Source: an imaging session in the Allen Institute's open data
# A grating that quiets visual cortex until the mouse runs

A screen full of moving, high-contrast stripes is the standard way to excite visual cortex. In the upper layers of this mouse's primary visual cortex it did the opposite. While the animal sat still, the excitatory cells were on average less active during the stripes than in front of a blank grey screen, and they became active when the stripes went away. Shrinking the stripes to a small patch turned them into a strong stimulus. So did leaving them as they were when the mouse broke into a run.

The rest of the hour had the same character. What each cell preferred changed very little. How much it fired depended on what surrounded the stimulus, how long the mouse had been running, where the eye pointed, and whether a new kind of stimulus had just begun.

## The circuit and the experiment

Layer 2/3 of primary visual cortex (V1) takes input from layer 4 and the thalamus and sends its output to higher visual areas. Each of its pyramidal cells responds to a small region of the visual field, its receptive field, and many prefer edges of one orientation. The cells excite one another and are restrained by several kinds of inhibitory interneuron. They also receive signals about movement and arousal.

This session, from the Allen Institute's V1 Deep Dive project, followed excitatory cells in a 16-week-old male mouse using the calcium indicator GCaMP6s. Six planes between 146 and 226 µm deep were imaged six times a second. Many cells appeared in more than one plane, so 2,476 outlines amounted to roughly 1,550 neurons. Interneurons were not labelled, and everything said about them below is inference.

The mouse was head-fixed, free to run, and had no task. It saw two-second drifting gratings, filling the screen in some blocks and confined to a 30° patch in others, along with small flashed spots, photographs, five minutes of grey, and 30 showings of a 30-second film. Both grating sizes and the film each came in an early and a late block. The mouse ran about a fifth of the time, typically at 46 cm/s, with its pupil about 40% wider than at rest.

The ordinary properties of V1 were present. The spots revealed a receptive field in 35% of cells, 38% distinguished among the patch gratings, and 81% followed the film repeatably. Below, "activity" means firing inferred from calcium, which blurs timing enough that responses can seem to start slightly early. Unless stated otherwise it is scaled so that 1 is the level in the still mouse facing the grey screen.

## Size and running set the sign of the response

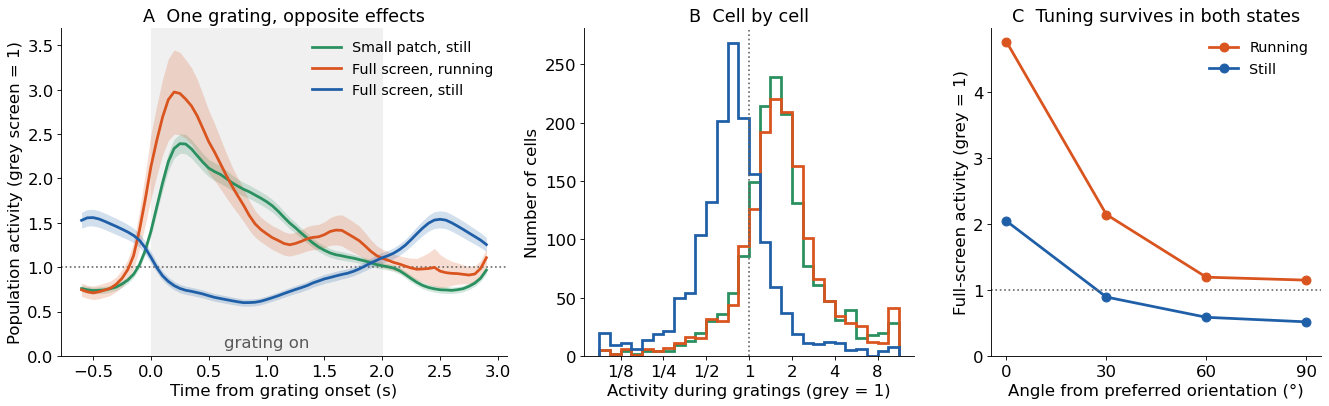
**1. In the still mouse, a full-screen grating excites a few cells and quiets the majority.** The patch raised population activity to 1.69. The same stripes across the whole screen lowered it to 0.76, with a trough of 0.60 at 0.8 seconds (panel A). Activity was below its grey level in 72% of cells, against 18% for the patch (panel B). The difference held at all six depths. When the full-screen grating ended, activity rebounded to a peak of 1.56 half a second later. The patch left no such rebound.

The suppression was selective in its outcome. Cells tuned to the patch still doubled their activity when the full screen showed their preferred orientation, but fell to half their grey level at the orientation at right angles to it (panel C). Even the best response was much reduced: at a cell's favourite patch grating, the full screen evoked about 30% as much as the patch did.

Some of the apparent suppression may belong to the neuropil, the mesh of fibres whose light leaks into each cell's signal. Counting only large calcium transients that stood clear of the neuropil, the patch gave 2.45 and the full screen 0.86, with about half the cells below grey and a rebound of only 1.25. By that stricter measure the full screen pushed activity below grey in the early block (0.66) but not in the late one (1.00). The failure to excite the population is therefore firm, while the depth of the dip varied.

This is a strong form of surround suppression. Other work has shown that somatostatin interneurons in layer 2/3 pool excitation over a wide area and inhibit pyramidal cells more as a stimulus grows (Adesnik and colleagues, 2012). Such inhibition could hold down every cell except those whose input matches the stimulus well. The rebound fits release from a general inhibition, since only 2% of cells showed any preference for the preceding direction during it, close to chance. Withdrawal of excitation from deeper layers could produce the same picture.

**2. Running reverses the effect, most strongly at first.** On 36 trials from about eight runs, the full-screen grating raised activity to 1.79, compared with 0.76 on 130 still trials, and the rebound disappeared. Activity was higher during the grating than in the gap after it on 86% of running trials and 32% of still ones. The reversal appeared in both blocks, on trials without rapid eye movements (1.63), and in the large transients alone (1.87). Tuned cells kept their orientation preference, and their activity was multiplied by about two at every orientation.

Much of that strength came from beginnings. Eight of the running trials were among the very first gratings of the session and averaged 2.8, while the rest averaged 1.5. In the one long run, activity during gratings fell from 3.1 in the first ten seconds to 1.1 afterwards. The sign stayed reversed, however, because activity in the gaps between those later gratings was only 0.6.

Running did not simply add excitation. During two runs in front of the grey screen, 41 seconds in all, activity fell to 0.77. Nor did a wider pupil in the still mouse act like a small dose of running. From the narrowest to the widest third of pupil sizes, activity during full-screen gratings went down, from 0.88 to 0.75 to 0.65. That trend was entangled with time in the session and largely vanished within blocks, so it does not prove that alertness deepens suppression. It does count against a single scale on which more arousal always means more response.

Running is known to weaken surround suppression in mouse V1 (Ayaz and colleagues, 2013), and here the change was large enough to flip the sign of the population response. The usual explanation is that running recruits VIP interneurons, which inhibit somatostatin cells. That account is incomplete, because somatostatin cells can respond more to large stimuli during running (Dipoppa and colleagues, 2018). The even doubling across orientations would also fit a stronger visual drive. This mouse almost never ran during the patch, so the session cannot separate a weaker surround from a general rise in gain.

## Starting to run differs from running

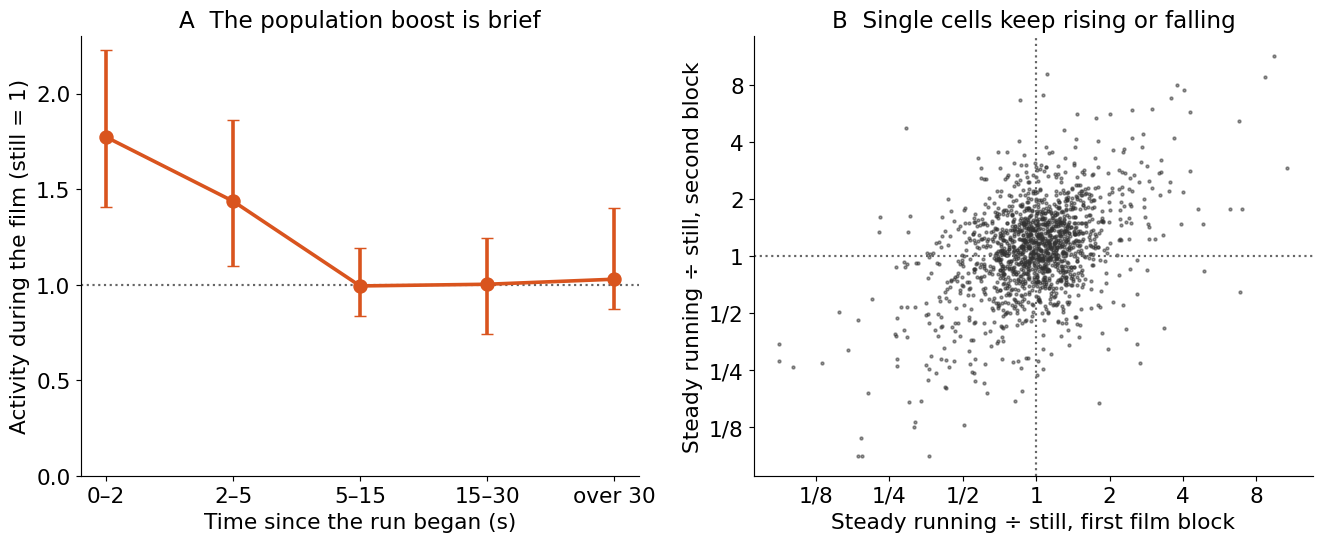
**3. During the film, the population's boost lasts about five seconds, but single cells stay changed.** Compared with the same moments of the film seen at rest, and leaving aside each block's opening showing, activity was 1.8 times higher in the first two seconds of a run and 1.4 times higher over the next three. After that the ratio was 1.0 (panel A, with 95% intervals). The decline occurred in all 13 runs that allowed the comparison. The mouse was not slowing down: it averaged 34 cm/s in the first five seconds and 43 cm/s afterwards, and its pupil stayed wide. The early boost survived, at 1.4 over the first five seconds, when moments near rapid eye movements were set aside.

The unchanged average concealed a redistribution. During steady running, 15% of cells were reliably more active and 7–9% less active, where chance would give 2.5% each. About 6% at least doubled their activity and 5% at least halved it. These tendencies were moderately repeatable between film blocks half an hour apart (rank correlation 0.34, panel B). Of the cells that changed twofold in the first block, 82% changed in the same direction in the second.

The effect also depended on the stimulus. A cell's change with running during the film barely predicted its change during gratings (correlation 0.15). With flashed spots and photographs, the population boost outlasted the first five seconds, at 1.5 to 1.7 times the still level, although those runs came near the start of their blocks.

Noradrenaline fibres in cortex are known to follow rapid pupil dilations, while acetylcholine fibres stay active throughout locomotion (Reimer and colleagues, 2016). One guess is that the brief boost reflects the first system and the lasting redistribution the second. Another is that inhibition takes a few seconds to catch up with a raised drive.

## The eye is part of the stimulus

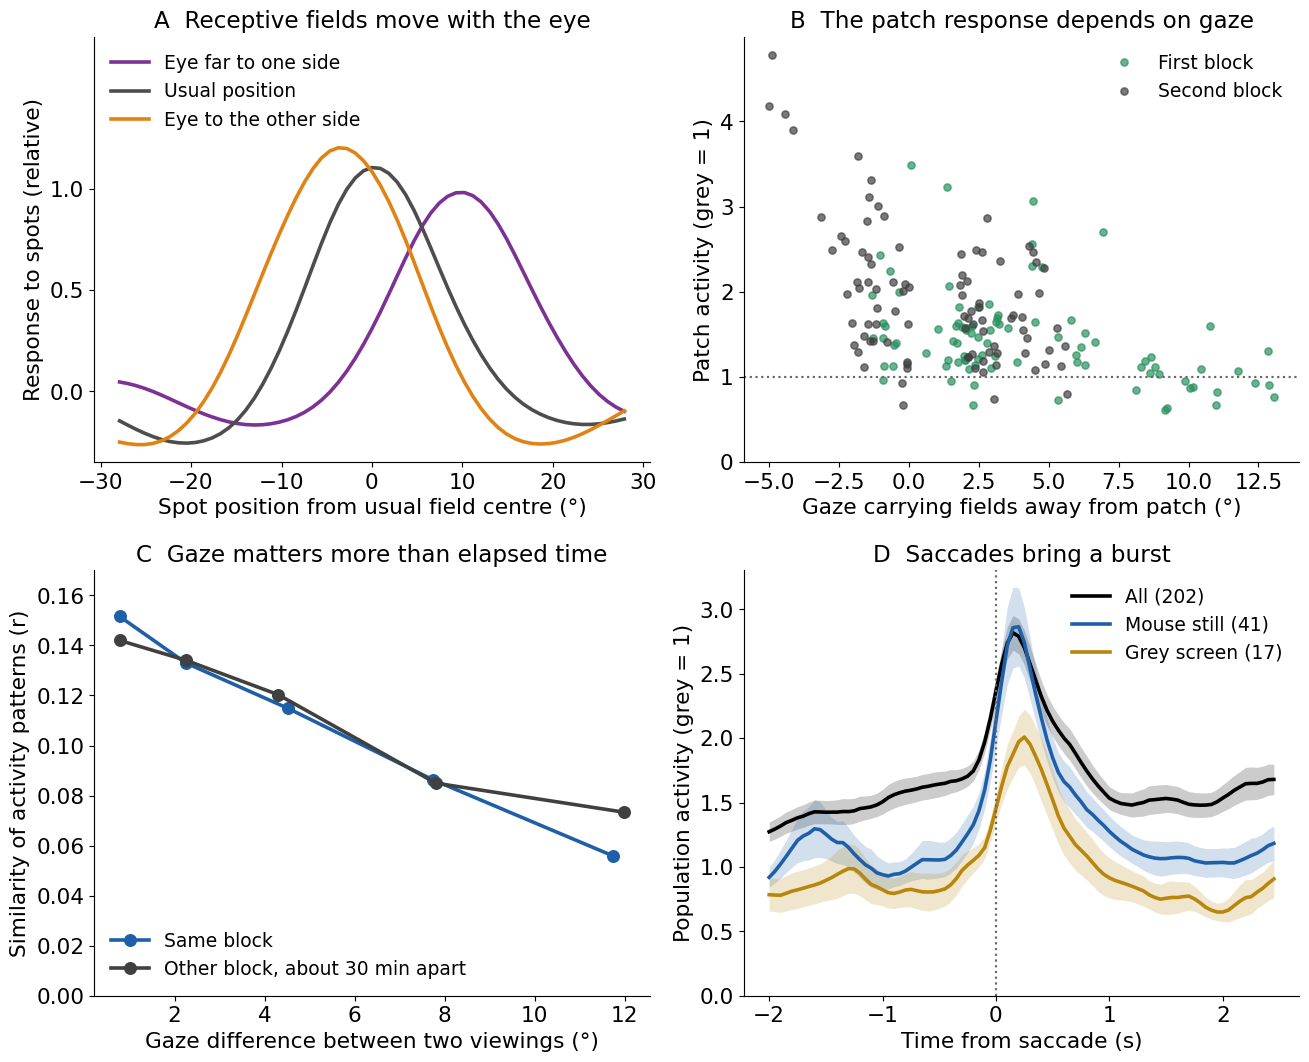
**4. Receptive fields move with the eye, far enough to lose a stimulus.** The eye jumped mainly along the horizontal and often stayed at its new position for tens of seconds. Between the most extreme gaze positions, receptive fields moved about 14° across the screen, while the response to spots kept nearly the same size and shape (panel A). Angles here are approximate: they assume the protocol's usual grid of 9.3° spots, and gaze is scaled from this shift of the fields.

This mattered because the fields were centred about 10° to one side of the patch's centre. For one minute of the early block, the eye carried them a further 8° or more away, and the population response to the patch vanished. Activity was 0.99 on those 21 trials, against 1.6 in the rest of that block (panel B). The pupil was wider during that minute, which argues against drowsiness. The cells whose fields lay nearest the patch still responded, at 1.4. In the late block, too, the response grew as the eye turned the fields towards the patch.

The likely mechanism is geometric. V1 maps the retina, and a turn of the eye would have put the patch largely outside these cells' fields. The patch response of 1.69 reported above therefore probably understates what a well-centred patch would do.

**5. Preferences hold across the session, and gaze changes the pattern more than time does.** Among 168 cells tuned in the early patch block, preferred orientation had moved by a median of 7° some 35 minutes later. It stayed within 30° in 88% of them, where chance is 33%. Alternate trials drawn from the same periods disagreed by about 5°, so most of the shift is measurement noise. The full pattern of responses across all gratings was somewhat less stable, correlating at 0.69 between blocks and 0.80 between alternate trials.

Any two viewings of the same half-second of film evoked only loosely similar patterns across the cells. In the still mouse their correlation was 0.11, whether they came from the same block or from blocks half an hour apart. Gaze made a much larger difference (panel C). The correlation was 0.15 when the eye pointed within 1.5° of the same place, and 0.06 when it differed by more than 10°. Despite this variability, the population identified which of the film's 60 half-seconds was on screen 85% of the time.

Stable tuning is what fixed input connections would give. Changes in behaviour are known to mimic drift in cortical responses (Sadeh and Clopath, 2022), and here a lasting shift of gaze could easily have passed for drift. One hour says nothing about drift over days.

**6. Saccades set off a burst that carries their direction.** The mouse made 202 saccades, or rapid eye movements, with a median size of about 7°. They came nine times a minute during running and twice a minute otherwise. Population activity rose from 1.5 beforehand to 2.6 in the following half-second (panel D). For the 41 saccades made with no running nearby, it rose from 1.05 to 2.5. Large transients became reliably more frequent in 11% of cells. The pattern across cells revealed which way the eye had moved for 88% of saccades, compared with 64% from activity a second earlier.

Part of the burst probably comes from the image sweeping over the retina. Yet activity also doubled, from 0.87 to 1.80, after the 17 saccades made in front of the grey screen. Mouse V1 is known to receive a non-visual, direction-specific saccade signal from the pulvinar nucleus of the thalamus (Miura and Scanziani, 2022), which is a plausible source. The evidence here is only suggestive, because the screen's edges remained visible and most of those 17 saccades came close to body movement.

## A film seen thirty times

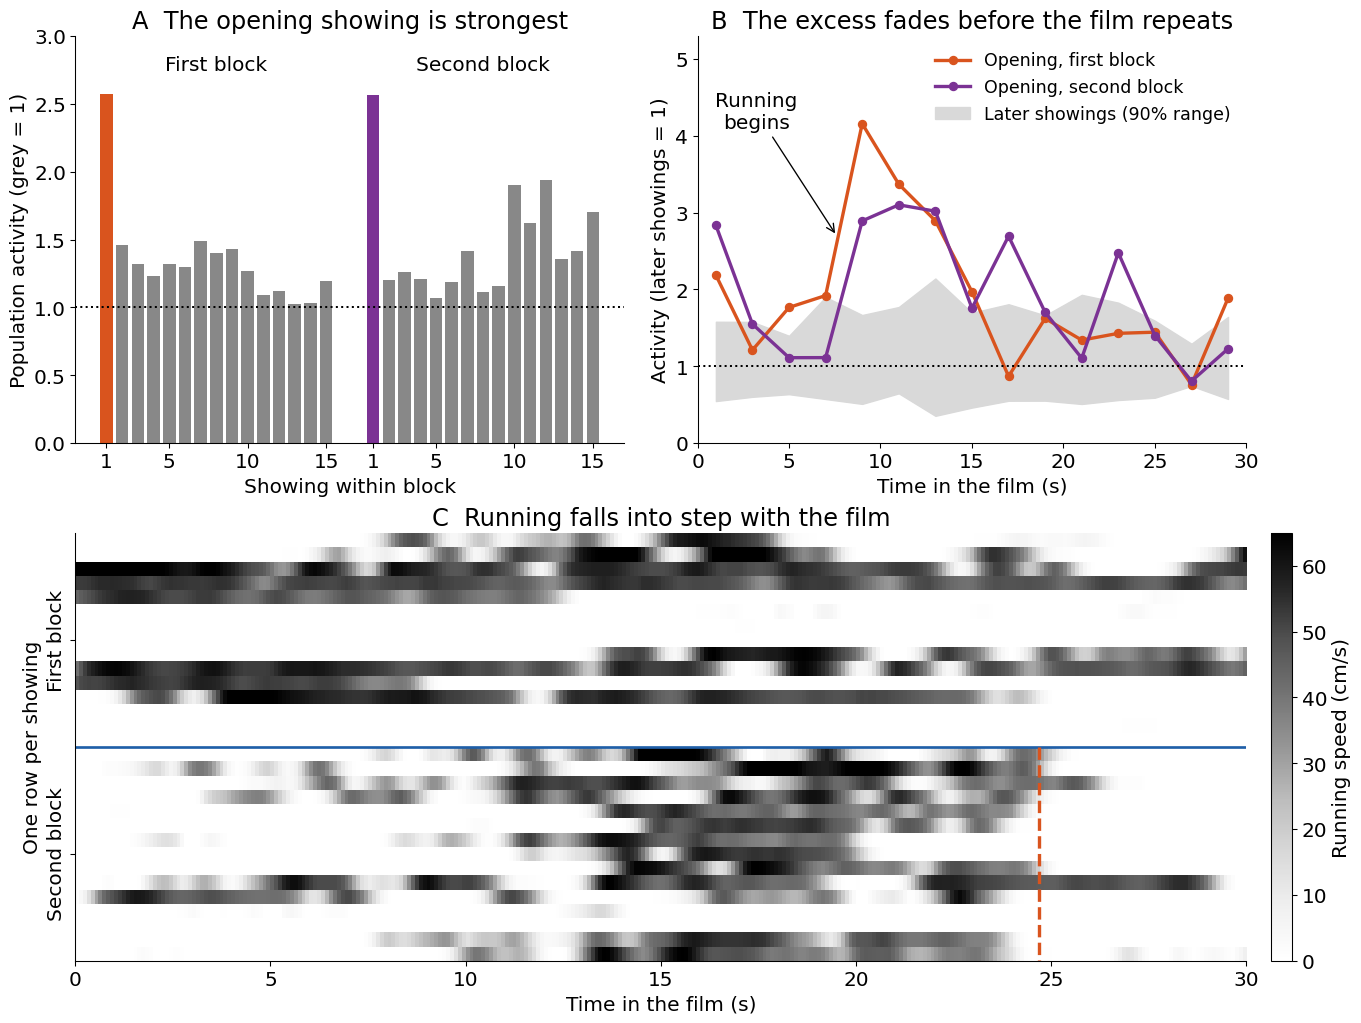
**7. The opening showing evokes twice the activity, but the excess fades before anything repeats.** The first showing of the film drove the population to 2.58. The second drove it to 1.42, already close to the 1.34 average of all later showings (panel A). After 21 minutes of other stimuli, the opening showing of the late block again gave 2.58, and the next gave 1.22. In all, 86% of cells were more active on opening showings than on the rest.

The excess began with a burst as the film replaced the grey screen (panel B). It peaked between 8 and 14 seconds, at about three times the level of later showings, when in both blocks the mouse began to run and its pupil widened by about half. Running was not the whole cause, since activity in still moments was 1.7 times that at the same moments of later showings. But over the last five seconds, with scenes not yet shown in that block, the ratio was down to 1.2, within the range of later showings.

A loop of twelve photographs, watched without running, gave 2.5 on the first pass and 1.1 on the second. All of that difference came from the opening second, when activity leapt to about 6.5. The remaining photographs gave 1.3 on the first pass and 1.3 on later ones. Both blocks of flashed spots opened with a similar burst, of about 6.

The decline therefore did not need a scene to be repeated, and it does not look like a memory of the film. It points to a brief alerting response when a new kind of stimulus begins, or to a general adaptation, such as synaptic depression, that builds up under continuous stimulation. With only two opening showings, the session cannot choose between those two explanations.

**8. Late in the session, the film came to pace the mouse.** In the late block, the mouse was running for 80% of the time between seconds 14 and 20 of the film, but only 11% of the time in its last five seconds (panel C). Ignoring pauses shorter than five seconds, runs began anywhere in the first half of the film and lasted from 9 to 53 seconds. Yet 9 of the 11 that finished within the block ended between 23.8 and 26.5 seconds, around the dashed line. Pairing the same starts and durations at random almost never produced such clustering (about 1 in 10,000, although the pattern was noticed before it was tested). The early block showed no reliable locking.

The imaged cells had a burst at 23.7 seconds, reaching more than twice their typical film level, just before the usual stop. It was present on showings when the mouse was sitting still, so it was not a product of stopping. One guess is that a salient visual event both excited V1 and made the mouse halt, but the film's images were not available to check this. Nothing shows that these cells caused the stop: the film evoked about six such bursts, and the mouse ran through larger ones near its start. The observation does mean that running cannot be treated as independent of the stimulus, even in an animal with no task.

## What this adds up to

In this piece of layer 2/3, orientation preference was stable, while the amount of activity varied twofold or more with circumstance. A large, regular pattern seen at rest left a few well-matched cells active above a quieted majority. Many of the strongest population responses came at moments of change: the start of a run, a saccade, or the arrival of a new kind of stimulus. One interpretation is that the circuit holds down input that is uniform in space or sustained in time, and relaxes that restraint briefly when the animal or its view changes. That is a hypothesis from one hour in one mouse, and testing it would require recording the interneurons as well.

